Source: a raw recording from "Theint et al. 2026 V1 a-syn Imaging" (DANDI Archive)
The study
Lewy body dementias involve alpha-synuclein aggregates in cortical neurons and impaired visual perception. The authors inject mouse primary visual cortex (V1) with alpha-synuclein pre-formed fibrils, which seed aggregates, or a control solution, and image awake mice through a cranial window over the following months.

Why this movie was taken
It is one of many recordings of spontaneous or visually evoked activity, not chosen for its content. Thy1-jRGECO1a mouse 306, awake and head-fixed, upper layers of V1, 2 months after injection; fibrils or control is not stated. Two-photon imaging of jRGECO1a, a red calcium indicator that brightens when neurons fire; it does not report aggregates. Left: fluorescence. Right: dF/F above each pixel's 30th percentile, black 0% to white +92%; faint flickering grain is photon noise. By protocol, gratings drifting in one of 8 directions were shown to the opposite eye for 1 s, with 3 s of gray between; onsets and directions are not in the file. Excerpt of about 60 s (raw frames 225-824 of 1500, 10 Hz), 4 averaged per frame (0.4 s), smoothed, rigidly aligned; motion in depth and bleaching uncorrected. Pixels 1.1 µm.

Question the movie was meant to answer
What activity, if any, do V1 neurons and their processes show while gratings are presented, and where and when?

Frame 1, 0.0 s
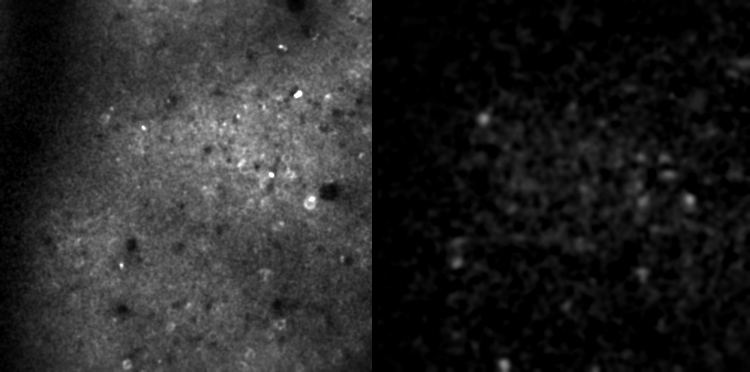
The upper layers of V1 hold excitatory pyramidal neurons embedded in neuropil, the mesh of dendrites and axons that carries their inputs and outputs. Thy1-driven jRGECO1a fills part of this population. Spikes open voltage-gated calcium channels, and the indicator brightens within tens of milliseconds and fades quickly once firing stops (half-decay about 0.1-0.2 s in Thy1-jRGECO1a lines [PMC6181368]), so each 0.4 s frame mostly reports firing from that frame or the one before. In healthy mouse V1, a drifting grating typically recruits a sparse, direction-selective set of neurons, while neuropil sums many inputs and can rise broadly with vision, running or arousal. The recording asks which elements become active and whether they do so together; stimulus times and treatment are unknown.

At this moment the network is mostly quiet, with a few neurons modestly active or still decaying from earlier firing. Ring-shaped somata, dark-centred because the indicator carries a nuclear export signal, stand out: the one beside the large dark profile (probably a vessel) and another at the lower edge show raised dF/F, as do a few scattered cells. The central neuropil is only faintly elevated. Several intensely bright compact spots show little dF/F, so they are probably not firing cells; indicator that builds up in lysosomes, as reported in these lines, is the likeliest source. The dark flank is likely shadowed or poorly labelled, so silence there is uninformative.

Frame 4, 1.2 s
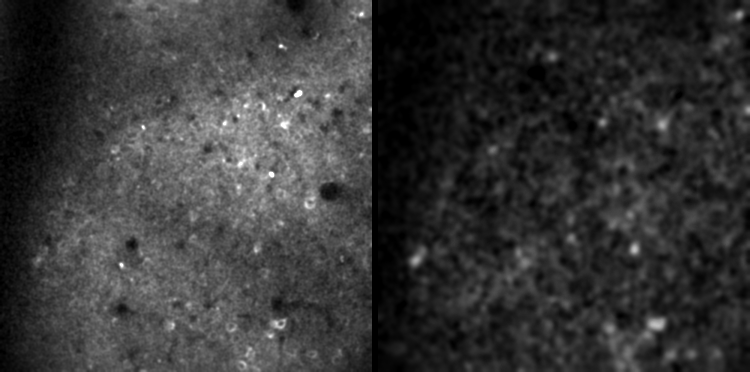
The network switches from near silence to a broad, shared activation within a single 0.4 s frame. Until 0.8 s it was only quieting: the soma beside the probable vessel and the one at the lower edge lost their raised dF/F, which supports the idea that they were decaying from earlier firing as calcium was cleared. At 1.2 s the neuropil brightens across most of the field, from about 1% to 13% dF/F, while a different, scattered set of neurons rises well above it: a close pair in the lower field, a cell toward the shadowed flank, and several others in the upper field.

Such a fast, widespread rise probably reflects synchronous input to many dendrites and axons, with only some neurons driven strongly to spike. A grating onset could do this, but so could running or arousal, and one event cannot separate them. The vessels and other unlabelled dark structures keep their outline and contrast, so a large depth shift is not the cause; the extra ring-shaped somata along the lower edge are more simply cells that have become active.

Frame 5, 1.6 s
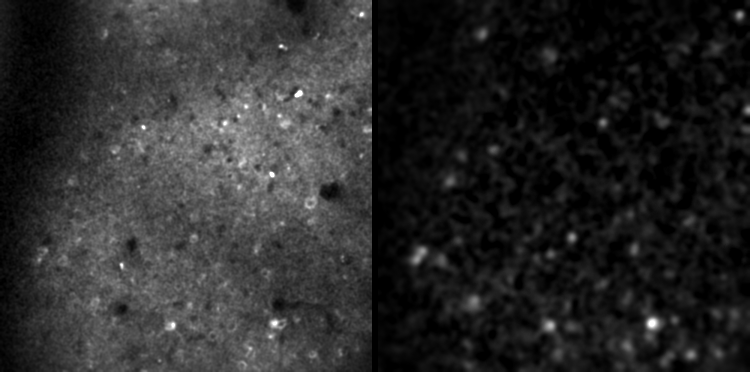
The shared activation falls by more than half as abruptly as it began, while firing continues in a sparse set of neurons. Neuropil dF/F drops from about 13% to 5% across the field within 0.4 s. Thin dendrites and axons can clear calcium quickly because of their high surface-to-volume ratio, and the indicator's own decay in this kind of mouse is faster than one frame, so a brief volley of input is enough to explain the fall. The dark vessels look the same before and after, so there is no need to invoke a movement in depth.

The neurons now diverge. One cell of the lower pair brightens further while its partner weakens, and the cell by the shadowed flank stays high, suggesting continued spiking. A lower-field soma to one side of the pair and several scattered cells rise newly, while two cells prominent at 1.2 s fade. Cell-specific changes of opposite sign point to separate drive to each neuron. Differences in tuning or response latency could explain them, but stimulus timing is unknown.

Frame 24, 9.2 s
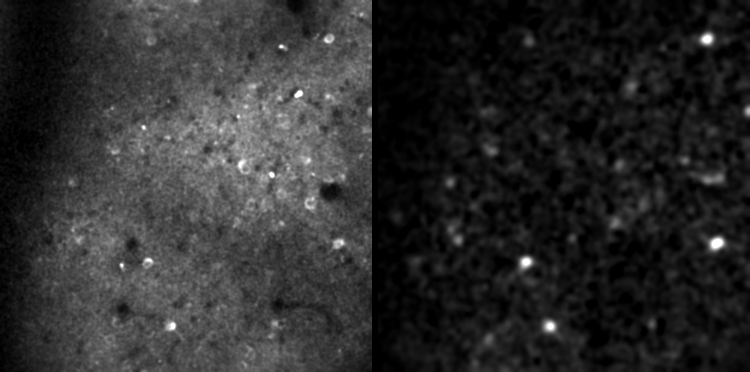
V1 fires in separate bouts with quieter gaps, and each bout recruits a different but overlapping set of neurons. Neuropil recovers to 8-10% at 2.0-2.4 s while the 1.6 s ensemble fades, and an upper-field soma, joined by a close neighbour, fires at 2.4-2.8 s. By 4.0 s almost no soma is active. A new group starts at 5.2 s together with a neuropil rise and peaks at 5.6-6.0 s; activity falls to a few weak signals at 6.8-8.0 s, and at 9.2 s four somata brighten strongly.

The bouts begin at 1.2, 5.2 and 9.2 s, exactly one 4 s grating cycle apart, so visual drive is now the leading explanation, though three bouts without stimulus times cannot prove it. One lower-field soma fires at 1.6 and 9.2 s but not at 5.6 s, while its neighbour fires in the second and third bouts, strongest at 9.2 s. Direction tuning or trial-to-trial variability could produce this. Neuropil is only 4-7% at 5.6 and 9.2 s, so strong somatic firing does not require a large sustained field-wide rise. An elongated signal along the edge of the probable vessel lies outside its unchanged outline and may be a labelled process.

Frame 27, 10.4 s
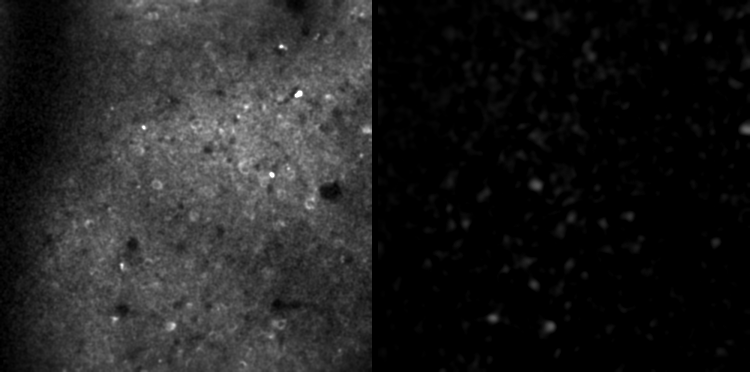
The 9.2 s bout winds down over about a second, with neurons falling out at different times. At 9.6 s three of the four strong somata remain bright while the upper one dims, and a few weaker cells join, including one by the shadowed flank and one near the centre. By 10.0 s the lower-field soma and the one below the probable vessel have dropped sharply, but the lower soma's neighbour stays bright until it too fades at 10.4 s. Because the indicator itself decays within a frame, staggered declines suggest that each cell stopped spiking at a different time. A second-long response would suit a 1 s grating, but onset remains unknown.

At 10.4 s fluorescence falls across the field to about 5% below its usual level while the vessels and fine branch stay unchanged, so much of the quiet is probably a real drop in activity after the bout, such as reduced input or recruited inhibition. The elongated signal by the vessel is clear for one frame only, too brief to tell a firing process from a small movement.

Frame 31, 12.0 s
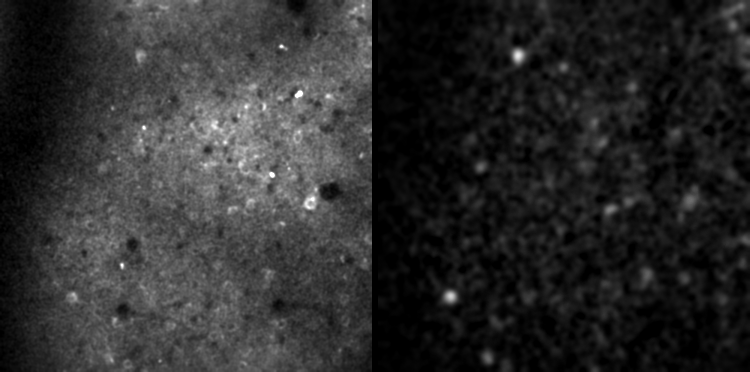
V1 falls nearly silent, then rises again broadly, with the active set changing within 0.4 s. The last lower-field signals decay by 11.2 s, when one upper-central cell begins to brighten. At 11.6 s the neuropil rises across much of the upper and central field and that cell peaks among a cluster of small central signals, perhaps somata or dendrites. By 12.0 s it has dropped and the cluster weakened, while an upper-field soma and one toward the shadowed flank become strongest. The soma beside the large vessel brightens too. The neuropil climbs for two frames, from about 1% to 7%, roughly half the size of the jump at 1.2 s.

The fine dark vessel branch and the other dark structures stay in view throughout, so this is probably real shared input and the newly bright rings are firing cells.

This event differs from the three somatic bouts: it is mostly neuropil, it builds gradually, and it falls between the 4 s steps, about 2.4 s after the 9.2 s onset. It therefore does not count against that rhythm. Spontaneous or arousal-related drive during the gray screen is plausible.

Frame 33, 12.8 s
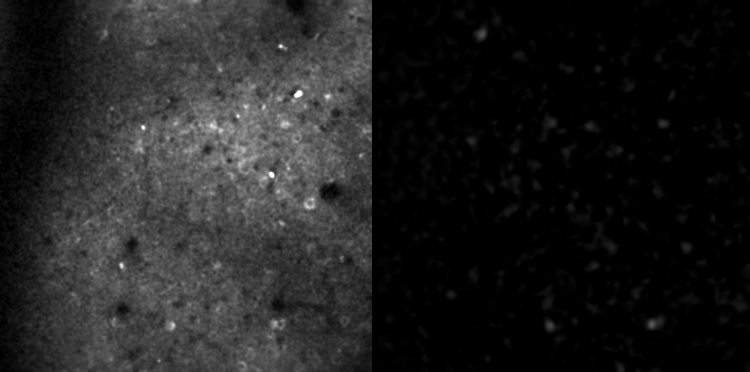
The shared activation collapses within 0.8 s, and one neuron fires against the trend on the way down. By 12.4 s the neuropil has lost much of its rise, and the upper-field soma and the one toward the shadowed flank have dimmed but stay visible, as expected if their spiking slowed and calcium was being cleared. Meanwhile a small central soma, only weakly active at 12.0 s, becomes one of the two brightest signals. Because it rises while the field falls, a late spike burst is likely.

At 12.8 s dF/F is near zero almost everywhere, with fluorescence about 5% below its usual level and weak signals left in a few lower- and upper-field somata. The vessels and fine branch are unchanged, so the disappearance of the earlier rings most simply means that those neurons stopped firing. The faint rings now visible in the lower field belong to cells that fired in the earlier 1.2-1.6 and 9.2 s bouts, so they may be starting to fire again.

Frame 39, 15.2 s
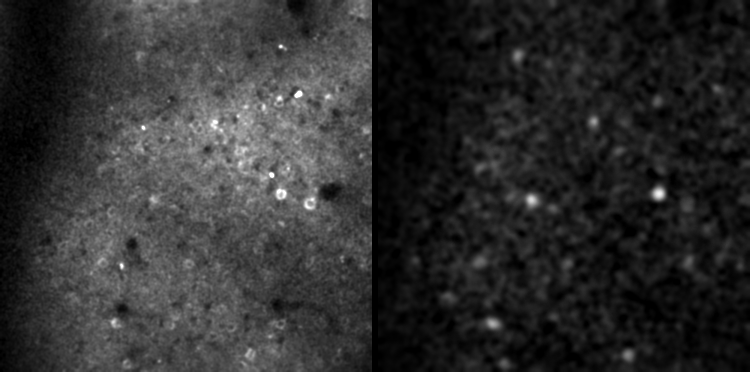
V1 passes through two bouts carried by different neurons. The first builds over 0.8 s: two lower-field somata that were faint at 12.8 s brighten through 13.2 s along with an upper-field soma and a pair near the shadowed flank, and about ten cells are active at 13.6 s. This gradual growth suggests that the weak 12.8 s signals were the first sign of firing. Most cells fade by 14.0-14.4 s, while faint neuropil activity persists and spreads before collapsing at 14.8 s. The neuropil therefore outlasts the somatic firing, perhaps reflecting inputs too weak or dispersed to drive spikes.

At 15.2 s the neuropil rises again to about 8% and a new set fires, strongest in a ring-shaped soma near the large vessel and one left of centre. Dark structures do not change, so the newly visible rings are probably active cells.

The 13.2 s onset is the fourth in a row spaced 4.0 s apart, which strengthens the case for grating drive. The neuropil-rich events at 11.6 and 15.2 s fall between these steps and may be spontaneous or arousal-related.

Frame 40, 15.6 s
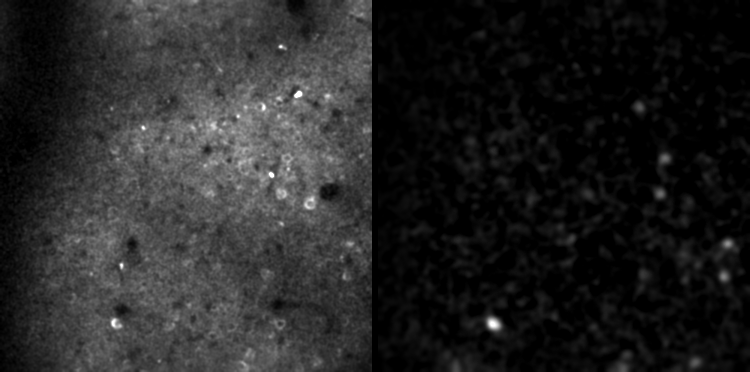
The shared activation at 15.2 s lasts only one frame, but one neuron becomes more active as the rest of the field quiets. The lower-field soma beside a small dark profile, moderately active at 15.2 s, is now by far the strongest signal, probably because it kept spiking or fired a late burst. The soma near the large vessel stays visible but drops steeply, as expected if its firing stopped and calcium was being cleared, while the left-of-centre and upper-field cells lose nearly all their signal.

Neuropil falls from about 8% to 1% in 0.4 s. The vessels and fine branch keep the same outline and contrast, so the fall and the loss of several rings most likely reflect the end of a brief input volley. Weak new signals appear in the upper field and at the edge beyond the large vessel; they could be a few cells beginning to fire, but they are too faint to read with confidence.

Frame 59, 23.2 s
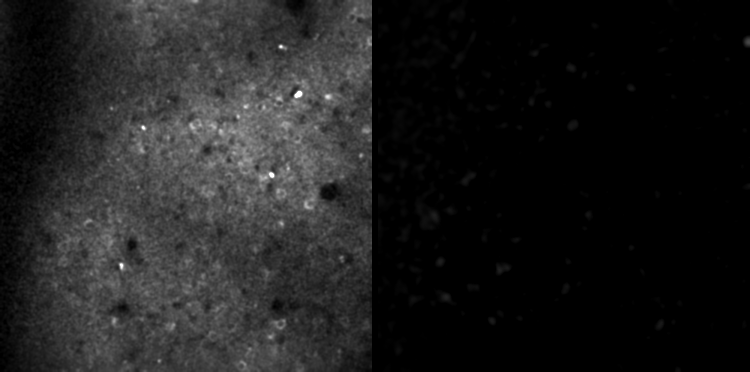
V1 goes on firing in brief bouts carried by changing sets of neurons, with most cells silent between them. The lower-field soma that dominated at 15.6 s is quiet by 16.8 s, when a faint neuropil rise accompanies a few modest cells. At 17.2-17.6 s a small bout follows: neuropil rises in the lower field and one lower-field soma fires, the one already active in the 1.6, 9.2 and 13.6 s bouts. An upper-field soma fires almost alone at 18.4 s. A larger bout begins at 21.2 s, with lower-field, flank and vessel-branch cells, and by 22.0 s some have dimmed while others fire near the flank, by the vessel branch and at the upper field edge. At 22.4 s another lower-field soma fires a strong burst.

The onsets near 17.2 and 21.2 s continue the 4.0 s series, so grating drive is now likely. The 21.2 s set shares the flank soma and the vessel-branch cell with the 5.2 s bout, 16 s earlier, a first hint that bout identity is not random.

At 22.8-23.2 s fluorescence falls about 10% below its usual level nearly everywhere. The vessel branch stays visible, so this is probably a real drop in activity after the bout rather than a change of plane.

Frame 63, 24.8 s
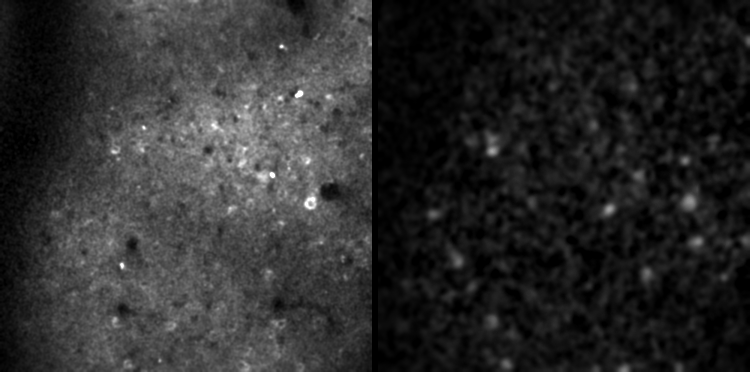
V1 neurons resume modest, scattered firing without a strong shared activation. By 23.6 s dF/F is back to its usual level. The vessels and fine branch look the same during and after the drop, so the recovery is probably a return of activity, and the first brightening of the soma beside the large vessel probably reflects real firing.

About a dozen cells are weakly active at 24.0 s, then most fade by 24.4 s as a central soma peaks. At 24.8 s that cell has lost its signal, while the vessel-side soma, which had dipped at 24.4 s, rebounds above its earlier level. A soma nearby and a close pair toward the shadowed flank also strengthen. These opposing changes probably reflect separate spike bursts.

Neuropil reaches about 6% at 24.8 s, so shared input is modest. This activity lies 2.4-3.6 s after the 21.2 s onset, in the gap between steps of the 4 s series, so spontaneous firing during the gray screen is more plausible than a grating response. The vessel-side soma was also raised in the gap at 12.0 s and dark during the bouts, which suggests that it prefers the gaps.

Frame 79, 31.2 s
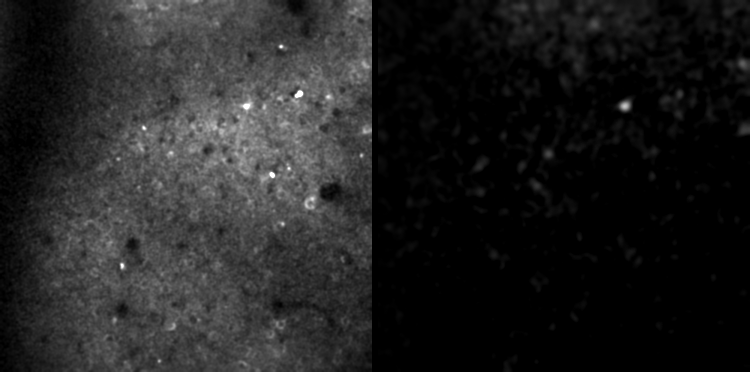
V1 fires two strong somatic bouts, exactly one grating cycle apart, with different leading cells. At 25.2 s a lower-field soma and one in the upper corner become brilliant and stay so until 26.0 s, with moderate neuropil; both drop by 26.8 s, and the soma beside the large vessel is dim by 26.0 s. At 29.2 s a second lower-field soma fires and stays brilliant through 30.0 s, probably in a prolonged burst, while the corner cell fires again for one frame. A central cell stays modestly active from 26.8 to 29.2 s, suggesting weaker, repeated or sustained spiking. Of two neighbouring upper-field cells, one fades as the other brightens, arguing for separate drive.

The onsets at 25.2 and 29.2 s extend the 4.0 s series. The sets also repeat: the 25.2-26.0 s leaders match those of 9.2 s, and the 29.2-30.0 s group matches 13.6 s, each 16 s earlier. With eight directions shown every 4 s, a fixed sequence in 45-degree steps would put the opposite direction of the same orientation 16 s later, so orientation tuning is a good explanation.

At 31.2 s the lower field falls below its usual level while the upper field does not, and one upper-field soma fires. The dark structures are unchanged, so this is probably a regional difference in input.

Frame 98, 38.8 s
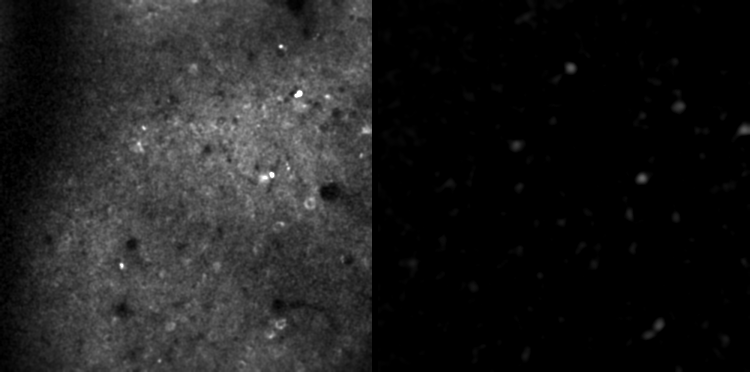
V1 has another shared activation, then two somatic bouts that repeat much earlier ones. From 31.6 to 32.4 s neuropil is raised across the field while the soma beside the large vessel and several scattered cells are bright; it collapses at 32.8 s. Dark structures stay constant, so this is probably real distributed input. A somatic bout starts at 33.2 s, and two lower-field somata become brilliant by 33.6 s as the vessel-side soma goes dark.

Both have faded by 35.2 s. A soma near the small lower-left dark profile fires at 36.0-36.4 s, and a second bout at 37.2-37.6 s adds its neighbour, a flank cell and one below the vessel branch. These cells dim by 38.8 s, when a few modest signals remain, including a central soma, and the field lies about 9% below its usual level. In the cluster beside the branch, the dominant cell differs between 33.6 and 37.6 s, just as it did between 1.6 and 5.6 s, so the two neighbours are driven separately and reproducibly.

The onsets at 33.2 and 37.2 s keep the 4.0 s series, and their members match the 1.2 and 5.2 s bouts, 32 s earlier. Eight directions at 4 s each take 32 s, so V1 is probably answering the same gratings again with the same neurons.

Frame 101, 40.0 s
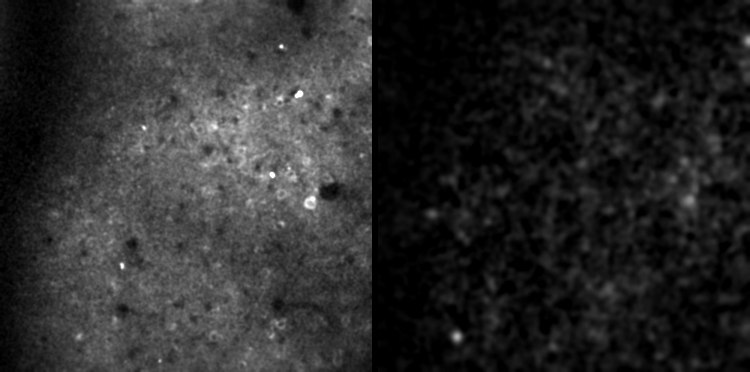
V1 shifts from scattered firing to a shared activation that is mostly neuropil. By 39.2 s the cells active at 38.8 s have nearly all lost their signal, and fluorescence stays about 10% below its usual level across the field. The vessels keep their contrast, so the central soma's disappearance most likely means that it stopped firing. Neuropil then recovers patchily at 39.6 s and rises to about 6% across most of the field by 40.0 s, probably as distributed input recruits many dendrites and axons.

Few somata rise far above this. A lower-field cell near the shadowed flank strengthens, a cell at the upper field edge stays active from 39.6 s, and two lower-edge cells fade after 39.6 s. The soma beside the large vessel brightens again, as at 12.0, 24.8 and 32.0 s. All of these moments lie in the gaps between somatic bouts, and it goes dark in the bouts, so it is probably suppressed when the gratings drive V1 and released during the gray screen. This 40.0 s rise comes 2.8 s after the last bout onset, so spontaneous or arousal-related input is more likely than a direct grating response.

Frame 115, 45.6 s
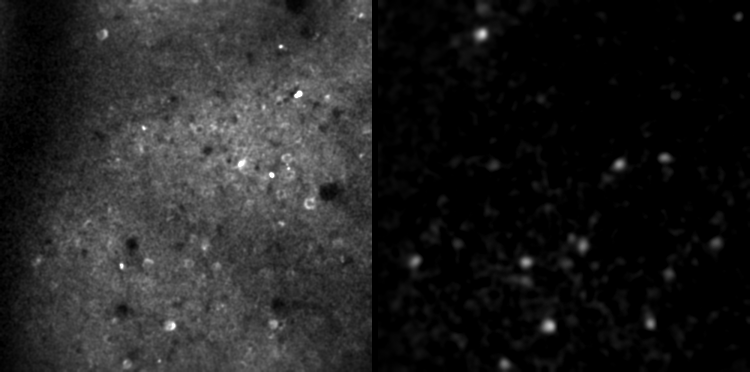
V1 alternates between neuropil-dominated activation in the gaps and strong somatic firing on the 4 s steps. The rise at 40.0 s wanes by 40.8 s. A bout starts at 41.2 s and peaks at 41.6-42.0 s, when two lower-field somata, one below the large vessel and the cluster beside the vessel branch fire with scattered others while neuropil is moderately raised. At 42.4 s two upper-field cells fire strong late bursts. By 42.8 s most signals have fallen, leaving weak activity around the large vessel, and by 43.6 s the field is nearly quiet.

Neuropil rises broadly again at 44.4-44.8 s with few strong somata; somatic firing starts at 45.2 s, and by 45.6 s the neuropil has dropped while about ten somata stand out. The shared input may bring some neurons nearer threshold, but the next grating alone could start the bout.

The 41.6 s set repeats the 9.2 s leaders and the 45.6 s set is nearly the same as that at 13.6 s, each 32 s earlier, including the upper-field soma toward the flank. This strongly supports repeated responses to the same gratings. The vessel-side soma is dark at 42.0 s but bright at 44.0-44.8 s, again preferring the gap.

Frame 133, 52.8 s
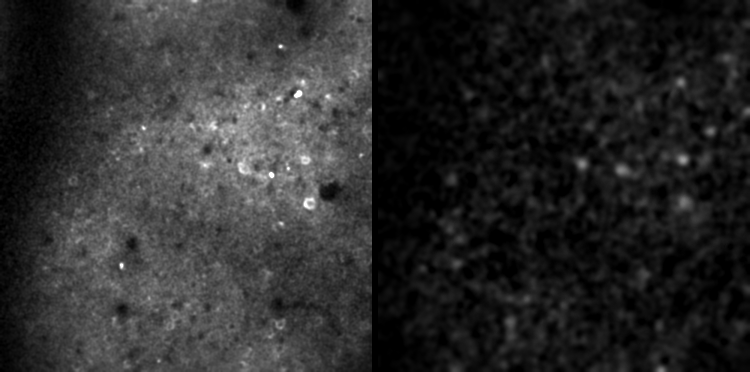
V1 drops out of the 45.6 s bout and spends several seconds in sparse firing before weak shared activity returns. By 46.8 s the lower-field somata have lost their signal, neuropil is raised in the upper field and depressed in the lower, and an upper-field pair and a cell nearer the flank are active. At 47.6 s a soma above the large vessel fires strongly and the vessel-side soma is bright. At 48.8 s fluorescence drops about 12% below its usual level everywhere, the deepest fall so far, with the vessels unchanged, so it is probably a real lull rather than a loss of focus.

At 49.2 s neuropil recovers to above baseline in the lower field only, followed by a flank soma at 49.6 s. This is the next 4 s step, and it is weak in somata, like the step at 17.2 s, 32 s earlier, when neuropil also rose in the lower field. A grating direction that drives few of these neurons would explain both, so the weakness does not break the rhythm.

At 50.4 s one upper-central soma fires almost alone; by 51.6 s it is silent and two other central cells are bright, and a further central soma fires at 52.4 s. By 52.8 s these have dropped and neuropil is mildly raised across the field, with modest signals near the large vessel, including its neighbouring soma.

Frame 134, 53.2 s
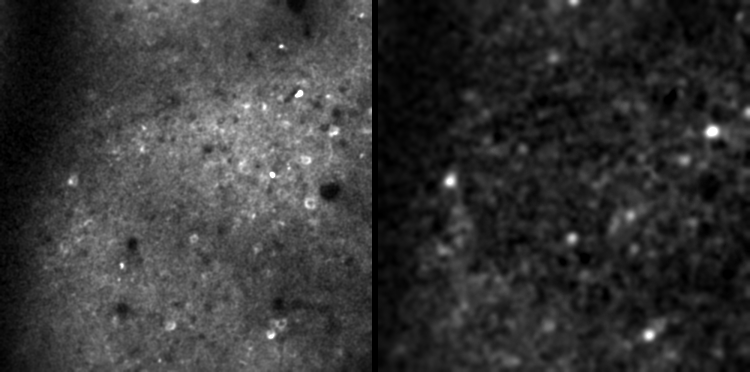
V1 starts a new somatic bout together with one of the strongest neuropil rises of the recording. Within 0.4 s neuropil doubles from about 6% to 12% across both the upper and lower field, close to the jump at 1.2 s, and a few widely separated neurons fire strongly. An upper-field soma that was only modestly active brightens sharply, joined by a soma by the shadowed flank and one in the cluster beside the vessel branch. A central soma also rises. The dark vessels do not change, so these are probably real spike bursts on top of strong shared input, perhaps grating drive combined with running or arousal.

The vessel-side soma loses its raised dF/F as the bout begins, as it has in earlier bouts, which fits suppression by the grating rather than coupling to shared input.

The bout comes 8.0 s after the 45.2 s onset, two grating cycles. Its flank, upper-field and vessel-branch cells are those that fired at 21.2-22.0 s, 32 s earlier, and at 37.2-38.0 s, 16 s earlier, as expected if the same orientation has returned.

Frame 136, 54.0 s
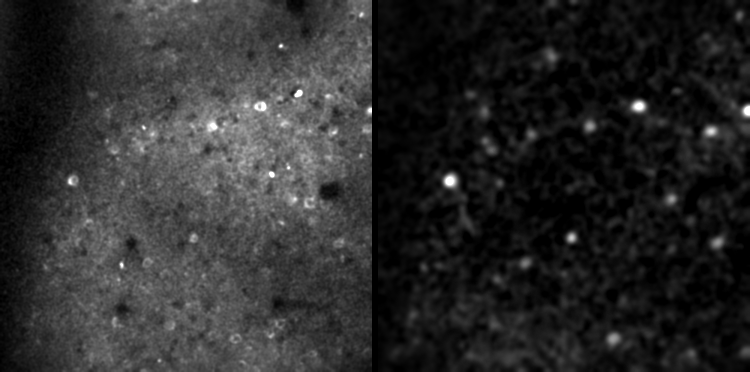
V1's somatic bout continues for 0.8 s and passes from neuron to neuron as shared input drops out. Neuropil weakens to about 7% by 53.6 s and 5% by 54.0 s, yet the flank soma stays bright and one at the far upper-field edge strengthens, probably through continued spiking. The cell in the cluster by the vessel branch loses most of its signal within 0.4 s, while the upper-field soma that led the bout fades gradually, so the two probably stopped firing at different times.

An upper-central soma rises modestly at 53.6 s and becomes brilliant at 54.0 s. This stepwise growth suggests a later burst, perhaps from longer response latency or local recurrent input. The vessels and fine branch stay as they were, so the newly visible rings near the large vessel and in the lower field are probably cells joining the bout. The roughly one-second span suits the 1 s grating, and the same flank and upper-field cells also stayed active for about a second in the bouts at 21.2 and 37.2 s.

